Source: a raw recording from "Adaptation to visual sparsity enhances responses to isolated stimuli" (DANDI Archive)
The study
The authors image genetically targeted neurons of the motion-vision pathways in the optic lobe of living, head-fixed flies by two-photon microscopy while the fly views light and dark patterns. They ask how these neurons adapt to stimulus sparsity, that is, whether contrast changes are rare and isolated or dense.

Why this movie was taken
It is one recording of many, covering several cell types and flies; nobody chose it for what it shows, and it may be uneventful. L3 lamina neurons, postsynaptic to photoreceptors, express GCaMP6f (brighter = more calcium) in a female 2-7 days old. One optical plane. Top: fluorescence at fixed contrast, gamma 0.8. Bottom: change from each pixel's median in this clip (grey none, white brighter, black dimmer). The clip is 0 to 59.69 s, 195 frames, starting 0.5 min into a 15 min recording; 4 raw frames are averaged per frame (about 0.31 s at the stated 13 frames/s; the file also carries a conflicting rate of 3). Background was subtracted and the images smoothed, the bottom panel more. Stimulus identity and times are not recorded, nor is the scale. Speckle is photon noise; paired black and white edges may be tissue motion; faint stripes may be stray stimulus light. Bleaching was not corrected. The picture may be rotated or mirrored.

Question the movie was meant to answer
Does calcium in L3 neurons change during visual stimulation, and if so when, where and in which direction?

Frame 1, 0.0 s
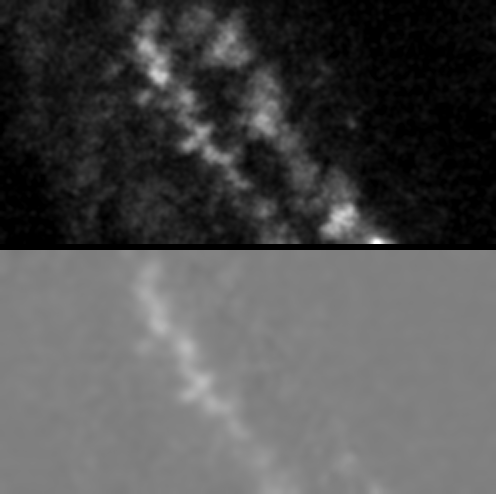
L3 neurons carry luminance information from the lamina into the medulla, and in this frame one row of them already holds calcium above its typical level for the clip. Photoreceptors R1-R6 release histamine in light, which opens chloride channels on L3 and inhibits it. When light dims, that inhibition lifts, L3 depolarises with graded potentials, and calcium enters its axon terminal, where it drives transmitter release. In other studies L3 terminals in medulla layer M3 brighten in darkness and stay raised, reporting luminance as well as contrast. The experiment asks how such signals adapt when contrast changes are isolated or dense.

The narrow, beaded row is probably a series of neighbouring terminals, roughly one per visual column, lying side by side in M3. GCaMP6f in this row is above its median along nearly its whole length, so many columns share the elevation, as they would if a large part of the visual field were dark. The broader parallel band has comparable fluorescence but sits near its median, apart from a slight rise at one end. It may contain axons or other weakly responding tissue. Bleaching or motion alone fits poorly, since the two bands differ and paired edges are missing. Without stimulus times, darkness remains a guess.

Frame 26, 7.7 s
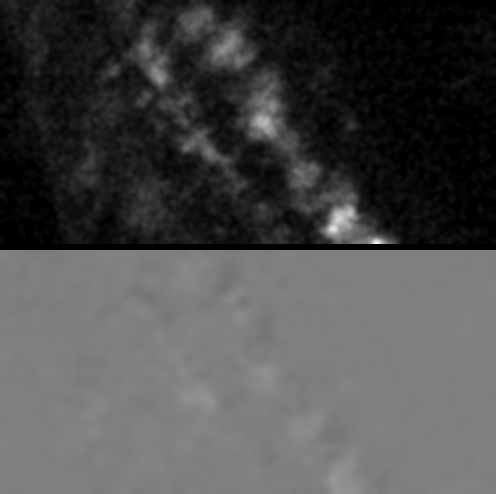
L3 terminals in the narrow row lose their raised calcium together and settle at their usual level. GCaMP6f falls most in the first second or so, declines more slowly until about 4 s, then stays near the median, while the broad band keeps its brightness. That selectivity argues against bleaching. The small patches above median in the broad band, some beside darker ones, could be slight tissue movement or focus drift, which might also contribute a little to the row's dimming.

Falling calcium fits renewed light: photoreceptors release histamine, L3 hyperpolarises, its calcium channels close, and pumps clear the calcium. The decline outlasts the sub-second decay usual for GCaMP6f, so calcium entry probably waned gradually or clearance was slow. Adaptation to a lasting stimulus could look the same, and without stimulus times I can't separate them. All columns lose calcium over the same few seconds, suggesting a shared cause, but not quite in step: the end that is dimmest at rest is down to about a fifth of its starting rise by 2.2 s, when mid-row still holds nearly half.

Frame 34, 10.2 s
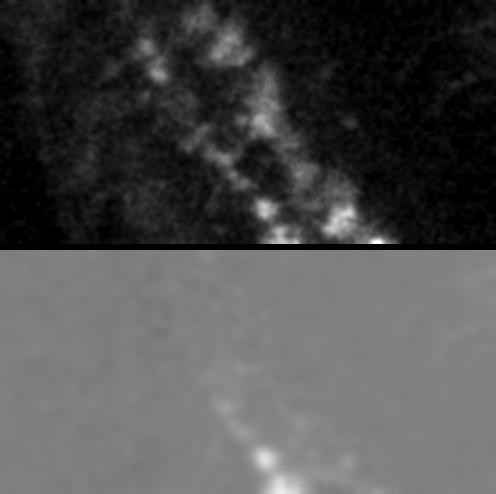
L3 terminals at one end of the narrow row take up calcium abruptly, while those at the other end stay at rest. The row sits near its median until 9.8 s. By the next averaged frame, about 0.3 s later, GCaMP6f has jumped in the end terminals, which had been dim, with a weaker rise tapering along their neighbours. The broad band hardly changes and no matching dark edge appears, so tissue motion is a poor explanation.

Because medulla columns map visual space, a dark bar or edge has probably reached only the part of the field these columns view. Less histamine there would depolarise L3 and open its calcium channels. The taper could mean that columns were darkened at different moments or to different degrees. Very faint curved streaks in the otherwise dark tissue brighten already at 9.8 s, one frame before the row. Their fibre-like shape suggests neurites of labelled cells serving columns reached earlier, rather than stray stimulus light. Unlike the earlier shared decline, this onset shows that neighbouring columns can respond separately.

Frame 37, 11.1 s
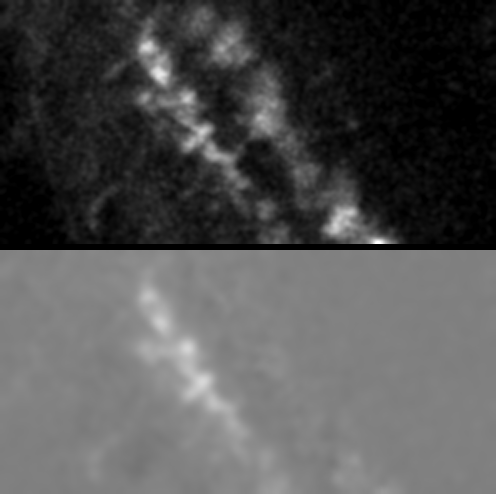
L3 terminals pass a brief calcium rise along the row, column after column. GCaMP6f peaks at about 10.5 s in the end that responded first and in its middle neighbours, then at about 10.8 s at the far end. It fades in the same order: by 11.1 s the first terminals are close to their median, while the middle and far ones, though dimming, remain clearly raised. The broad band keeps its brightness, so movement or focus drift cannot explain the wave.

The earlier taper now looks like the front of this wave. A dark bar sweeping across the visual field would probably produce it, disinhibiting each L3 in turn and inhibiting it again as light returns. A lasting dark edge fits less well, because L3 usually stays active in sustained darkness, though strong adaptation could shorten the response. Spread between neighbouring cells is possible, but the retinotopic map makes a moving stimulus the simpler guess.

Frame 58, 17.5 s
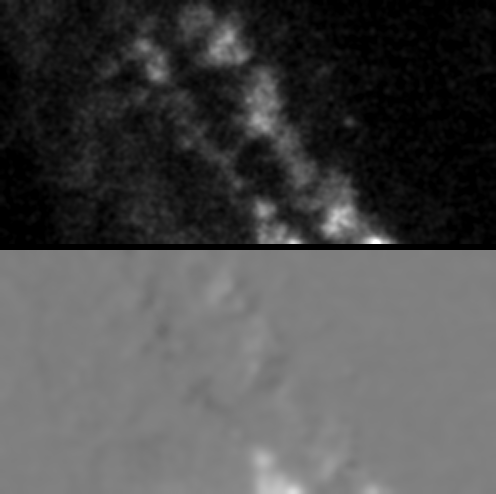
L3 terminals at the end of the row that led the earlier wave take up calcium again, after the whole row had returned to rest. GCaMP6f falls almost to its median by 12.3 s, with only a trace left at the far end, then stays nearly flat until at least 16.6 s. By 17.5 s the leading terminals are strongly raised while the middle and far ones are not. Paired light and dark edges along both bands suggest a slight tissue shift, which may explain the small changes there but not this large, local rise.

The new onset comes about 7 s after the last and in the same columns, so a dark feature has probably entered the same part of the visual field again; one repeat cannot establish a rhythm. Whether the rise will travel is not yet visible. Because calcium cleared within about a second this time, the slower decline at the start more likely reflected lingering calcium entry than sluggish pumps.

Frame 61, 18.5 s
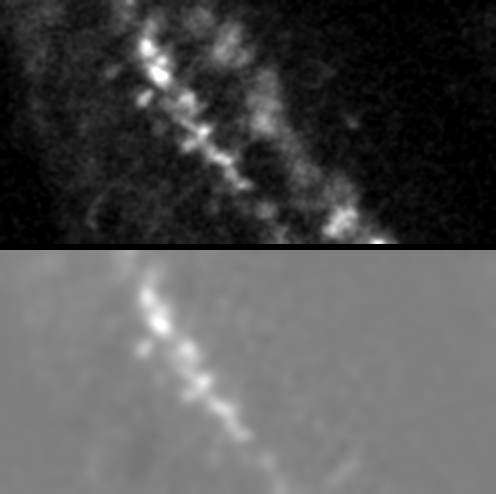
L3 terminals pass a second calcium wave along the row in the same direction as the first, so the response has now repeated in order as well as place. GCaMP6f peaks in the leading terminals at 17.8 s, when the middle ones are only partly recruited and the far end is still at rest. The middle peaks at about 18.2 s as the far end joins, and by 18.5 s the far terminals are brightest while the leading ones are almost back to median. The rise at 17.5 s was therefore only the onset.

The front crosses the row in a little under half a second, as before, though 0.3 s frames time it coarsely. A dark bar repeatedly sweeping the same path would probably do this, each L3 depolarising as histamine release drops and recovering when light returns. The quick fall behind the front again favours brief dimming over a lasting dark edge. The broad band stays near its median, so tissue movement cannot explain the sequence.

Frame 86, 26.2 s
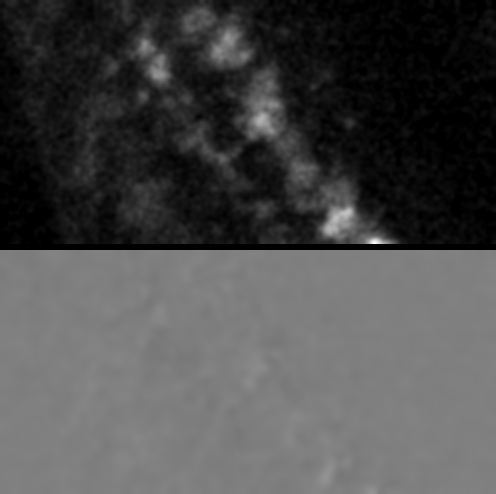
L3 terminals clear the calcium left by the second wave and then stay at rest, with no third wave visible. By 19.7 s the leading terminals are at rest, but the resting-bright terminals at the far end still hold about a third of their rise and mid-row about a sixth, so calcium lingers longest where the wave arrived last. By 20.9 s the whole row is near its median, and it stays close to it until 26.2 s. Returning light probably restored histamine inhibition of L3, closing calcium channels while pumps removed the remainder; the far columns either saw dimming for longer or clear calcium more slowly.

The first two waves began about 7 s apart, so a regular repeat should have started near 25 s. The row is quiet at both 24.9 and 26.2 s, which argues against a fixed 7 s rhythm. Irregular or sparse stimuli are possible, as is a feature that missed these columns. Complete adaptation seems less likely, as the second wave was still strong. The very faint dimming in mid-row around 24 s is too small to call inhibition. The broad band stays steady, which argues against a large focus change.

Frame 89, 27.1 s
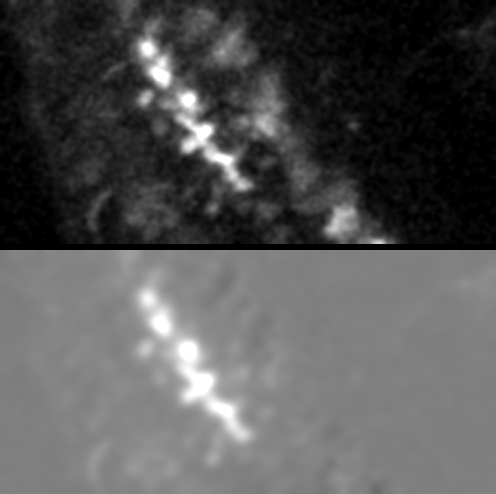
L3 terminals fire a third calcium rise, and this time it starts at the opposite end of the row, in the resting-bright terminals that came last in both earlier waves. The row is still at rest at 26.5 s. At 26.8 s GCaMP6f rises strongly only in these terminals. By 27.1 s they are brighter still and mid-row is strongly raised, while the terminals that led the first two waves remain at rest. The order has therefore reversed, and the pathway had not adapted to silence during the pause.

The gap is about 9 s, against roughly 7 s before, so the events are irregular in time as well as in starting place. A dark edge or bar now crossing the same columns the other way, lifting histamine inhibition from each L3 in turn, is the likely cause. A fixed chain of excitation from one end of the row would not reverse, so the order more probably comes from the visual input. A thin arc beside the row brightens with mid-row, as it did in the earlier waves, so it is probably a responsive neurite. The broad band changes only slightly, far too little for movement to explain this rise.

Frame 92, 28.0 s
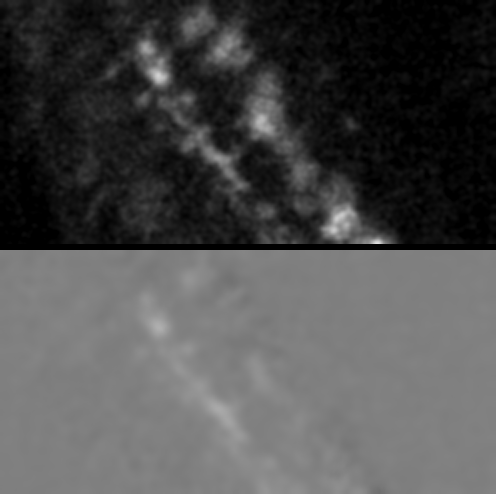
L3 terminals complete the third wave in reverse order and clear most of its calcium within about 0.6 s. By 27.4 s the resting-bright terminals that led it have dimmed, while the leaders of the first two waves, still at rest at 27.1 s, join strongly as the last in line. By 27.7 s the whole row is fading, and by 28.0 s only weak elevation remains. The front took about half a second from first to last terminal, much like the first two waves, as a bar moving at similar speed in the opposite direction would.

The drop behind the front fits a dark bar better than a lasting edge, with returning light restoring histamine inhibition and closing L3 calcium channels. The fall is about as fast as GCaMP6f can report, so calcium entry probably stopped abruptly. One resting-bright terminal, though recruited first, keeps about a third of its rise at 28.0 s, when the last-recruited terminals have nearly recovered. Clearance therefore does not follow recruitment order, and the resting-bright terminals seem to hold calcium longer whichever way the wave runs. Faint changes in the broad band suggest slight tissue movement, which could contribute to that residue.

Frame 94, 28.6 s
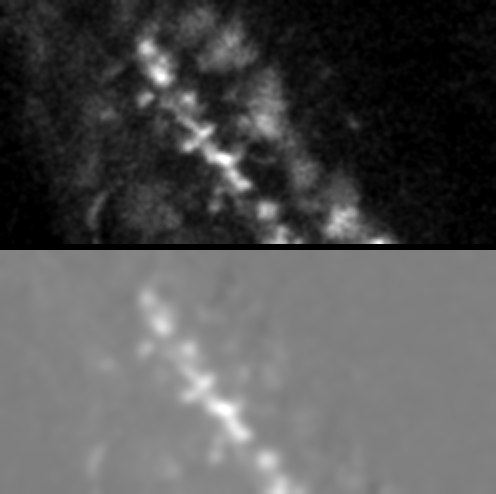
L3 terminals take up calcium a fourth time, now along the whole row almost at once. GCaMP6f had continued to fade until 28.3 s, leaving a trace mainly in the resting-bright terminals and part of mid-row. By the next averaged frame both ends and the middle are all strongly raised, the middle most, and small side branches stand out. Neither end lags by about half a second as in the waves, so any sequence is now too fast to resolve.

Shared dimming of these columns' part of the visual field could disinhibit all these L3 cells together, as could a faster dark edge or one lying along the row's visual axis. The dimming is probably not everywhere: the faint fibres in the otherwise dark tissue, which brightened with the third wave, do not join in. The onset comes only about 1.8 s after the third wave began, so that response left little lasting suppression. The broad band looks slightly softer, suggesting a small focus shift that cannot explain so large a rise. The thin arc brightens again with the row, as expected of a responsive neurite.

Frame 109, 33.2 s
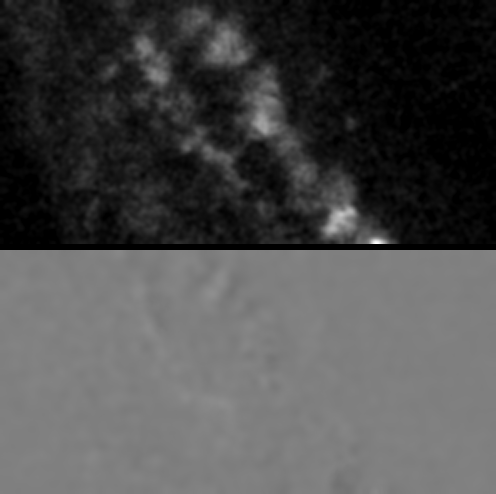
L3 terminals hold their calcium high for about 3 s after the shared onset, then clear it, unlike the brief waves before. GCaMP6f peaks at about 28.9 s and sags slowly from there, losing roughly a third in mid-row by 30.8 s but more than half at the end that led the first two waves. At 31.7 s that end has faded most, while mid-row and the resting-bright terminals remain clearly raised. The resting-bright terminals even regain some calcium between 31.4 and 32.0 s before falling. Little elevation is left at 32.6 s, and the row is near its median by 33.2 s.

Prolonged dimming over these columns would keep L3 free of histamine inhibition and its calcium channels open, so darkness lasting seconds now fits better than a fast, narrow bar. The slow sag could be adaptation and the final fall returning light, perhaps reaching the columns at the original leading end first. The late regain may be a second, weaker dimming, or a small tissue shift. The decline at the clip's start may have been the end of a similar event.

The arc, and a thin process running from mid-row, brighten and fade with the terminals, so they are probably responsive neurites. The broad band again stays steady.

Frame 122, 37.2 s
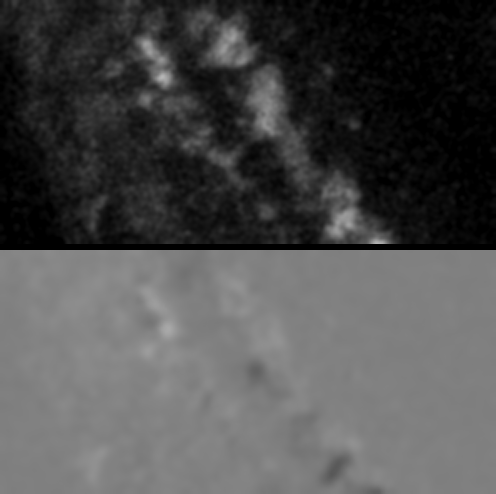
L3 terminals stay quiet after the long response, and those at the end of the row that is brightest at rest settle below their usual calcium. GCaMP6f there is reduced by nearly a third from about 33.8 to 36 s, while the rest of the row and the broad band stay near median. The dip persists, lacks a clear matching bright edge and spares a thin process right beside these terminals, so focus drift is a weak explanation. It may be an undershoot: renewed light could hyperpolarise these cells strongly enough to close calcium channels that normally leak a little. It is still far smaller than the rises.

By 37.2 s the same terminals are modestly above median, but the tissue has shifted too: the broad band shows paired bright and dark edges, and its small neighbouring spots move along with it. Part of this rise, and the faint brightening of surrounding neuropil, is therefore probably movement. A new calcium response may be starting, but this frame cannot establish it.

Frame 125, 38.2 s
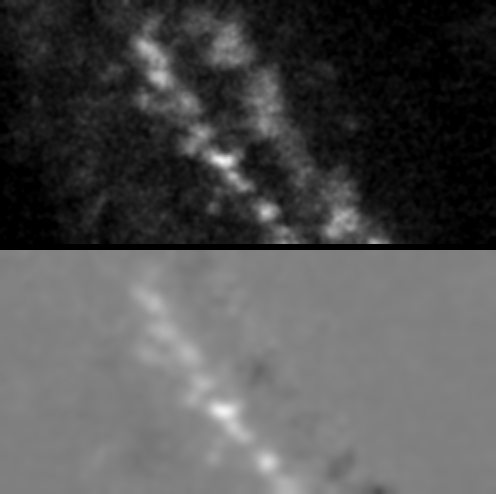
L3 terminals pass a fifth, brief calcium rise along the row, again in the reverse direction, as in the third wave. GCaMP6f climbs almost everywhere by 37.5 s. The terminals brightest at rest, which came last in the first two waves, are already fading at 37.8 s, while those at the opposite end are still rising. By 38.2 s the whole row is dimming, with most calcium left in the middle and toward the end that led those two waves. This front crosses the row faster, within about one averaged frame.

The modest rise at 37.2 s, which I put down partly to movement, was probably also this wave's start. The broad band's dark spots persist, so a small shift remains, but it cannot produce this sequence.

A dark bar crossing the same columns the opposite way would explain it. A second reversal weakens further the idea of a fixed lag or fixed spread between cells. L3 need not detect direction itself: column order carries it, and in other studies direction selectivity first arises downstream, in T4 and T5 (PMC5582866). The arc flashes and fades early, as a responsive neurite near the first columns would.

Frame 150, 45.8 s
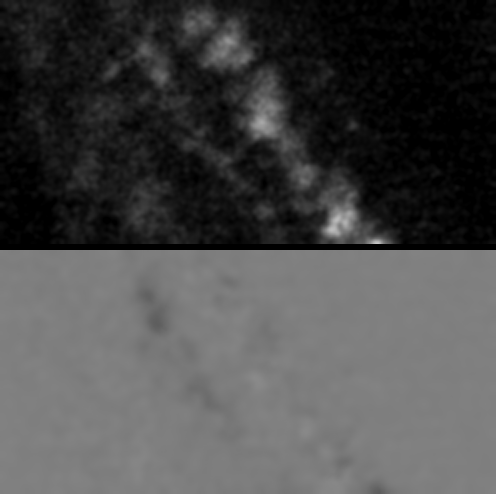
L3 terminals clear the fifth wave and remain without a new rise, then those brightest at rest slip below their usual calcium. GCaMP6f is nearly back to median by 39.4 s, with a trace left in these terminals and mid-row, and the row is close to median at 40.6 and 41.8 s. By 43.4 s the resting-bright terminals are dimmer than usual. They stay so through 45.8 s, by nearly a third, when a dip is also visible in mid-row; the opposite end hardly changes.

This repeats the dip before the fifth wave, but the delay of several seconds weakens my idea of an undershoot following a response. Brighter light could be increasing histamine inhibition and closing calcium channels that leak at rest, most detectably where resting calcium is highest. The broad band largely keeps its brightness, so bleaching of the whole plane is unlikely. The thin process beside the dimmed terminals also keeps its brightness and merely stands out more, so a slow focus drift would have to affect the terminals alone; it is possible but less likely.

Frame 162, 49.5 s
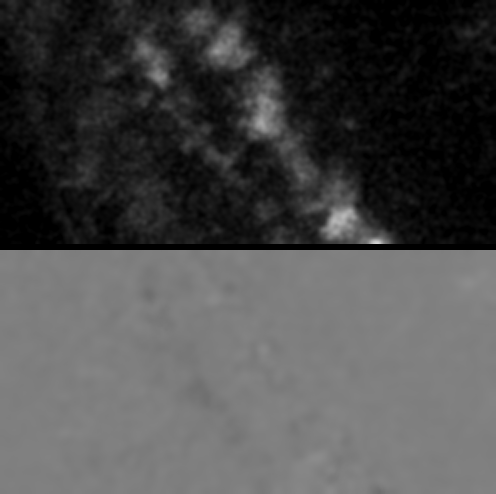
L3 terminals stay at rest, with no sixth rise, while the dip in those brightest at rest fades. GCaMP6f there is still reduced at 47.1 s, returns close to its median by 47.7 s, then dips slightly again at 48.9 s and is only marginally low by 49.5 s. As the dip lessens, the side process beside these terminals dims a little, and paired edges along the broad band at 48.3 s show the tissue moving, so movement or focus probably contributes to this recovery. It need not explain the dip itself, during which that process kept its brightness; whether brighter light strengthened histamine inhibition then stays open.

About 12 s have passed since the fifth wave began, the longest gap between onsets so far. The columns have probably seen no strong dimming, with light-driven histamine release keeping L3 calcium entry low. The quiet cannot distinguish missing input from adaptation, although the strong response after the earlier pause favours missing input.

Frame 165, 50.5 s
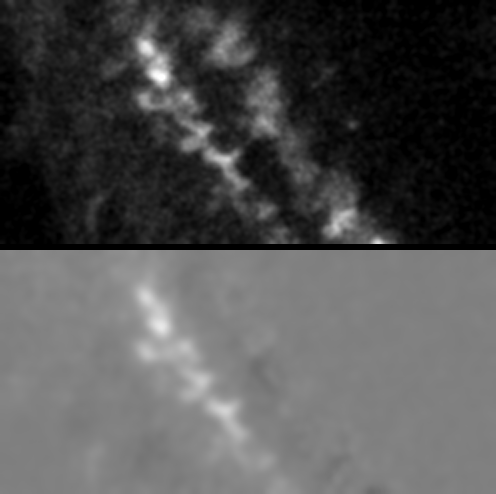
L3 terminals end their long quiet with a sixth brief calcium rise, and it again runs in the original direction. At 49.8 s GCaMP6f is already strong in the leading terminals and part of mid-row, while those brightest at rest have barely changed. By 50.2 s the whole row is raised, though the first terminals are already dimming. By 50.5 s the leaders are close to median and most calcium remains at the far end.

A dark bar has probably swept these columns along its earlier path, briefly relieving each L3 of histamine inhibition. The same row has now carried waves both ways, so visual input, rather than fixed coupling between cells, most simply sets the order. This strong response after about 12 s of quiet supports missing input over lasting adaptation. A side process near the leaders lights early and fades with them, as a responsive neurite would. The broad band shows only slight edges, so tissue movement cannot explain the wave.

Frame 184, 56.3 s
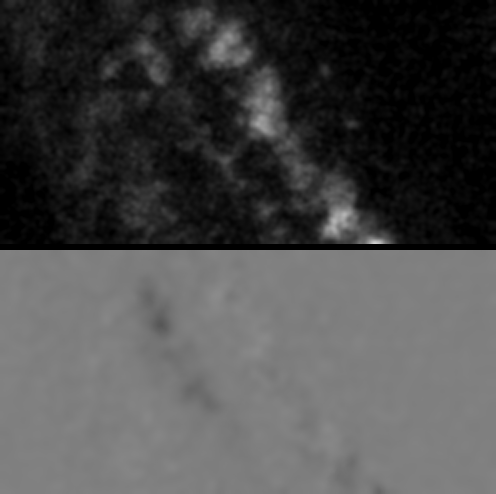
L3 terminals clear the sixth wave within about 1.5 s and then sink gradually below their usual calcium, with no seventh rise. At 51.4 s GCaMP6f is raised only in the far terminals, the last to be recruited. Mid-row is already slightly low at 52.3 s, the far, resting-bright terminals follow by 53.5 s, and the dip deepens slowly in both until 56.3 s, while the original leading end stays at rest level. The broad band keeps its brightness, so bleaching of the whole plane is a poor explanation.

The dip is confined to part of the responsive row and lacks matching bright edges, and the thin process beside the far terminals does not change brightness. That modestly revives stronger histamine inhibition: sustained or increasing light could close the calcium channels still open at rest. Its slow growth does not resemble a rapid rebound after the wave. A slow focus drift limited to these terminals cannot be excluded, but nothing nearby shows it. The dip remains much smaller than the rises.

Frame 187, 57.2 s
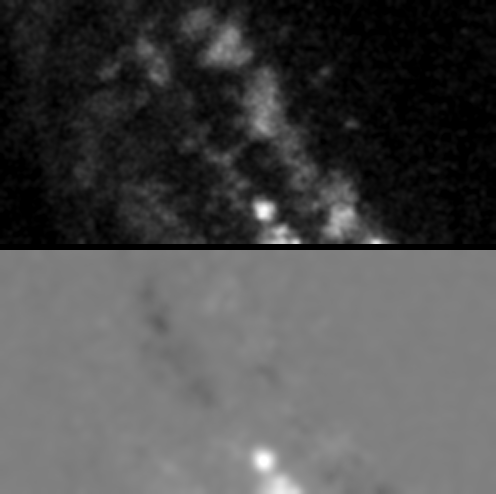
L3 terminals at the original leading end take up calcium a seventh time, abruptly and so far in only a couple of columns. The whole row is still at or below median at 56.9 s. By the next averaged frame GCaMP6f is strongly raised in one compact terminal and its neighbour, while mid-row and the far, resting-bright terminals remain slightly low. Sharp onset beside quiet neighbours suggests that each terminal follows its own column's input, with little immediate spread.

A dark edge has probably just reached the part of the visual field viewed by these columns, reducing histamine release and opening L3 calcium channels. The onset comes about 7.5 s after the sixth, near the first gap, but the varied intervals between still argue against a fixed rhythm. Whether this rise will travel is not yet visible. The small dip neither ended before the onset nor prevented a strong response in the leaders; its cause remains unclear. The broad band changes only slightly, so tissue movement cannot explain the jump.

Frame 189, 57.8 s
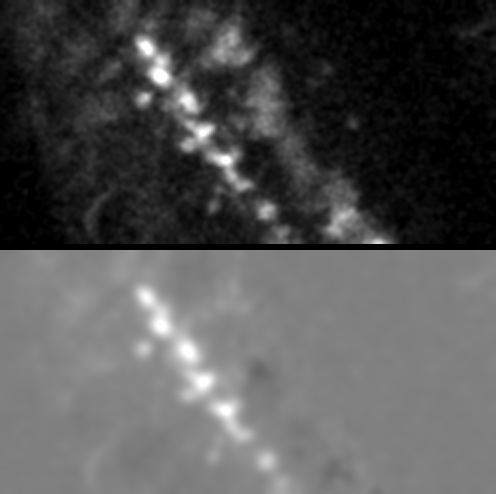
L3 terminals carry the seventh calcium rise along the whole row in the original direction, so the local onset was the front of another wave. At 57.5 s GCaMP6f is brightest in the leading terminals and the near part of mid-row, weaker further along, and still near or slightly below median at the far end. By 57.8 s the far terminals are strongly raised, while the leaders have dimmed but remain above median.

A dark bar has probably swept these columns again, briefly relieving each L3 of histamine inhibition; the leaders' early decline fits returning light. The front takes about half a second, close to the first three waves, suggesting similar stimulus speed despite irregular intervals. The far terminals go from near rest to a strong response within one averaged frame, so whatever caused their dip did not prevent calcium entry. The arc and a side process near the far end brighten too, as responsive neurites would, while the broad band changes little, against movement as the cause.

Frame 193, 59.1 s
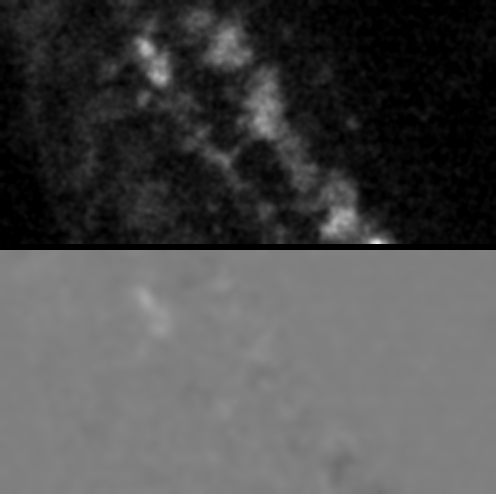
L3 terminals clear the seventh wave in the order they were recruited, as expected if light returns to each column behind a moving dark bar. By 58.2 s the leading terminals are almost at rest and mid-row GCaMP6f has lost more than half of its rise, while the far, resting-bright terminals remain strongly raised. These fade more gradually and are still slightly above median at 59.1 s. They were recruited about half a second after the leaders but reach half of their peak about 1.1 s later, so they may buffer or extrude calcium more slowly, or their columns may stay dim longer. The dip before the wave has not returned, and the arc fades with the row while the broad band changes little.

Across the clip, this row shows strong, transient calcium rises, mostly travelling, in either direction, and once prolonged and shared, with no obvious loss of responsiveness. Visual drive is the likely cause, but without stimulus times adaptation to sparsity cannot be measured here.

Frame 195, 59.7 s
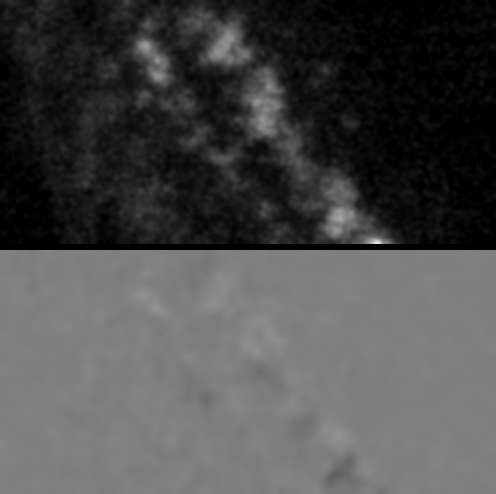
The far, resting-bright L3 terminals finish clearing calcium from the seventh wave, and no new rise begins before the clip ends. Their GCaMP6f dims again by 59.4 s and is only marginally above median at 59.7 s, about 2 s after it was strong, while the leading terminals and mid-row stay at rest. Calcium entry has probably stopped under renewed light, leaving pumps to remove the remainder.

These terminals also kept a trace longest after the first and second waves, and one of them did so after the third, although they were then the first to be recruited. That supports a property of these terminals, such as slower calcium removal, over their place in the queue, although longer dimming in the columns they serve could look the same.

The broad band now shows paired light and dark edges, and a small dark spot in mid-row appears with them, so slight tissue movement explains these better than a calcium change or a returning dip.

